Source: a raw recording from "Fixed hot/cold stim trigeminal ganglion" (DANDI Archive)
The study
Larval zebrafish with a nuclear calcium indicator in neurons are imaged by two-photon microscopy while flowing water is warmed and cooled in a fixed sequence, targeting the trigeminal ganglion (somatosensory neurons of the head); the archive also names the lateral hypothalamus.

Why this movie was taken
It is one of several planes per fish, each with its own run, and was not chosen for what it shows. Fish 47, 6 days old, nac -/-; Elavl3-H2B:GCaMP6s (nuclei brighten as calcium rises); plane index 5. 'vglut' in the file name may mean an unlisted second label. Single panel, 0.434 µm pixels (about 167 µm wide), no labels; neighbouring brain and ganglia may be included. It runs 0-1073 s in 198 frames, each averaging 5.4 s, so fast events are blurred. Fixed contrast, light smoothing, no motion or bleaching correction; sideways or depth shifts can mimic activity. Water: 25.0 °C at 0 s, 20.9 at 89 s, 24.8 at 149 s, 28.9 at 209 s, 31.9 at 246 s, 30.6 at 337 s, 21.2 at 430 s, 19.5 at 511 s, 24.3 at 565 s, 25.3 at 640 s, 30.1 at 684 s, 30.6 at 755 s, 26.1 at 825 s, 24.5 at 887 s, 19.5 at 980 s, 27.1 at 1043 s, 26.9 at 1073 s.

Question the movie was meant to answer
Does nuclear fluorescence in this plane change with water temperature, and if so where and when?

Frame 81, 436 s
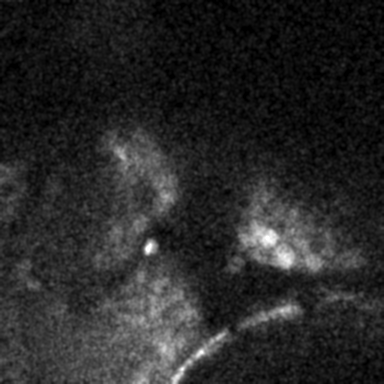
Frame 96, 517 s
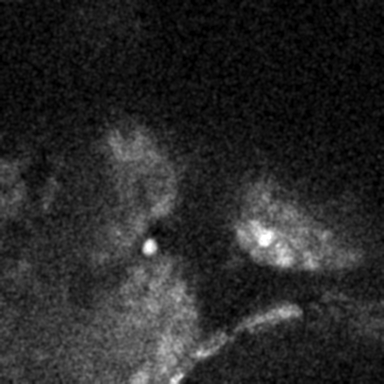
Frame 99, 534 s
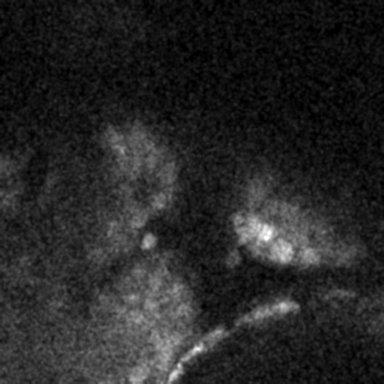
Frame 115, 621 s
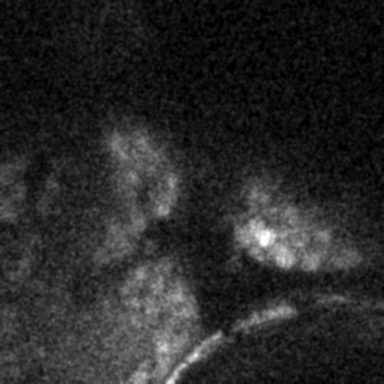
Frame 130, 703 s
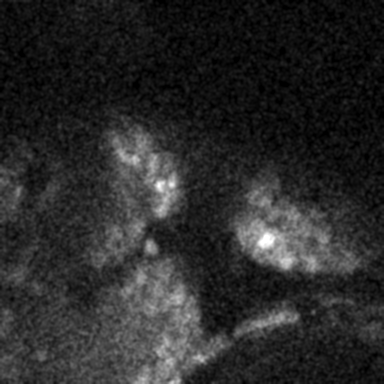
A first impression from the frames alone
A single isolated neuron holds high nuclear calcium through sustained cold. Seen: the nucleus is nearly invisible at 376 s, about half strength by 398 s, bright from about 403 to 523 s, then faint by 561 s and almost lost by 577 s. It climbs again within about 893-910 s and stays mostly bright to 986 s. The boundary band and wedge outline change little across both onsets, while the nearby strand dims. It also brightened in the first cooling (76-98 s), but was already half bright near 24.4 °C. It stays bright while the water changes slowly from 21.2 to 19.5 °C. Inference: tonic coding of cold level, possibly boosted by fast cooling. The steep rises begin near 26 °C in the second cooling and near 24 °C in the third, so one fixed threshold does not fit. A lone cold cell outside any evident ganglion could be a displaced sensory neuron or a brain neuron. Short warm-water appearances (for example 643, 703 and 1073 s) and the abrupt drop at 1013 s show that focus also affects it.

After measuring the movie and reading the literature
One isolated neuron brightens in cold water
In one baby zebrafish, a single lone nerve cell between packed groups of cells brightened in all three coolings of one recording and clearly in two of three in a second recording, staying bright through over a minute of near-steady cold; tissue movement changes how strong this looks but does not seem to create it.

The decisive test, a calcium-independent nuclear label in the same cell, cannot be run here, and two measurements went against a simple cold-level code: the second plane shows the cell quite bright in some warm frames, and its first cooling response is weak. With that said, cooling does appear to switch on one small nucleus, in one fish, in the gap between a strand and a packed cell mass.

In the main movie it brightens in 3 of 3 coolings. It rises within about 25 s in the second and third, stays high from 430 to 523 s and most of 910-986 s, and fades on rewarming. In a separate run one plane away it brightens clearly in 2 of 3.

Movement is the main worry. Tissue shifts by up to 8 pixels and depth changes too. In plane 5 the nucleus keeps a similar size while its amplitude is five-fold lower in warm water, which looks like dimming and not blur. Frames matched for depth by surrounding tissue give cold above warm in 41 of 41 cold frames, from three coolings. Temperature predicts held-out blocks and depth does not. In plane 4 the frame count is the same, but the first cooling is only 0.124 v 0.100, regressions fail, and the focused cell reaches 0.287 at 28.5 °C against 0.437 in cooling. Those warm appearances fall in warming steps, when the tissue moves most; passing focus is likely, a warming response is not excluded. The five-fold contrast is therefore a plane-5 figure.

The plateau does not decay between 430 and 518 s, supporting a sustained response, though water still cooled from 21.2 to 19.5 °C.

I first thought the cell preferred cooling over rewarming at equal temperature. It does so cleanly only in the second cycle (7 of 7 frames in each plane). Plane 4's first cycle goes the other way, and assuming the fish leads the thermometer by 10-15 s removes the effect in plane 5 and nearly in plane 4. I no longer claim it. The same lag may account for part of the reader's puzzle about thresholds, but not for the bright start at about 24.5 °C.

Averaging and display scaling cannot create minute-long plateaus; uncorrected depth motion could create part of the signal.

Seen: a repeated, cold-locked brightening of one nucleus. Untested: cause, mechanism, cell identity. No counterpart appeared in two other fish, one plane each. The record gives no results. Sustained cold firing is known in mouse skin fibres (PMC5492152), the nearest paper opened; what remains new is one isolated example in a larval fish.

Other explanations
1. Depth or sideways motion alone (about 10%): the tissue moves with temperature and a warm cell can look bright in plane 4. Against: matched-depth counts and similar width in plane 5. The depth index is compressed at the plane-5 end and is imperfect. The decisive test, a calcium-independent label in the same cell, does not exist here.
2. Temperature effect on the indicator or optics (about 3%): wedge and mass do not brighten at onset and strand cells go the other way.
3. Motor, arousal or other state-linked activity (about 5%): no behaviour record, not testable.
4. Within the main explanation, a phasic response with slow decay (about 15%): no decay from 430 to 518 s, but water still cooled from 21.2 to 19.5 °C, so no true hold exists.
5. The cell also responds to fast warming steps, v the cell sweeping through focus, for the warm appearances in plane 4: cannot tell; focus is more likely because they coincide with the displacement peaks.
6. Direction dependence v probe lag: assuming the fish leads the thermometer by 10-15 s removes the mean cooling/warming difference in plane 5 (R2 0.79 to 0.85) and nearly in plane 4 (0.59 to 0.67-0.69). Probe timing is preferred.
7. Identity: displaced peripheral sensory neuron v brain neuron: cannot tell.

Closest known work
PMC5492152 (opened, passages), nearest: mouse skin cold fibres; TRPM8-positive fibres give sustained static firing in cold with less adaptation. Same: sustained response to cold. Differs: mouse, spikes in identified peripheral fibres, much colder stimuli. PMC8320254 (opened, passages): mouse sensory ganglia in vivo; cold-sensing neurons few and small in controls. Same: sparse cold cells by calcium imaging. Differs: species, brief strong cold. PMC12633415 (opened, passages): larval zebrafish trpa1b trigeminal GCaMP6s with AITC, CBD and noxious heat; no cold responses in the passages returned. PMC13121368 (opened, passages): zebrafish CaMPARI2 mapping; no match for cold. PMC6078804 could not be opened. Left as new: only one example in larval zebrafish, at an unusual isolated position.

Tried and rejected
Direction dependence, my first reading, was tested and downgraded. Own-cycle matched frames dimmer on warming: plane 5 7/8, 7/7, 2/3; plane 4 0/7, 7/7, 1/3, with poor depth matches for many frames of cycles 1 and 3; a 10-15 s probe lead removes it in plane 5 and nearly in plane 4. The earlier cross-cycle matching used mostly cooling frames from the second cycle, and 2 plane-4 pairs there did not show it clearly or went the other way (0.12 v 0.14; 0.12 v 0.11).
Depth alone: not favoured but not excluded without a reference label. Plane-4 depth regression failed and is not support. Plane 3 and plane 1: cell absent; a different cell in the mass flashes in plane 3 at frames 15-21. Fish 59 bright isolated nucleus (x172,y250) hardly changes on cooling (0.767 to 0.778), near display ceiling. Cold-on cells in plane 1 and fish 42 were not depth-controlled. Plane-3 temperatures in a check used plane 4's protocol for plotting only.
Processing: 13-frame averaging (5.4 s) cannot make minute-long plateaus but blurs fast events and motion; smoothing and fixed contrast cannot make a temperature-locked change, clipping only flattens peaks; the excerpt is essentially the full run (2574 of 2576 frames). Lack of motion and depth correction is the one processing-related route to a false signal.

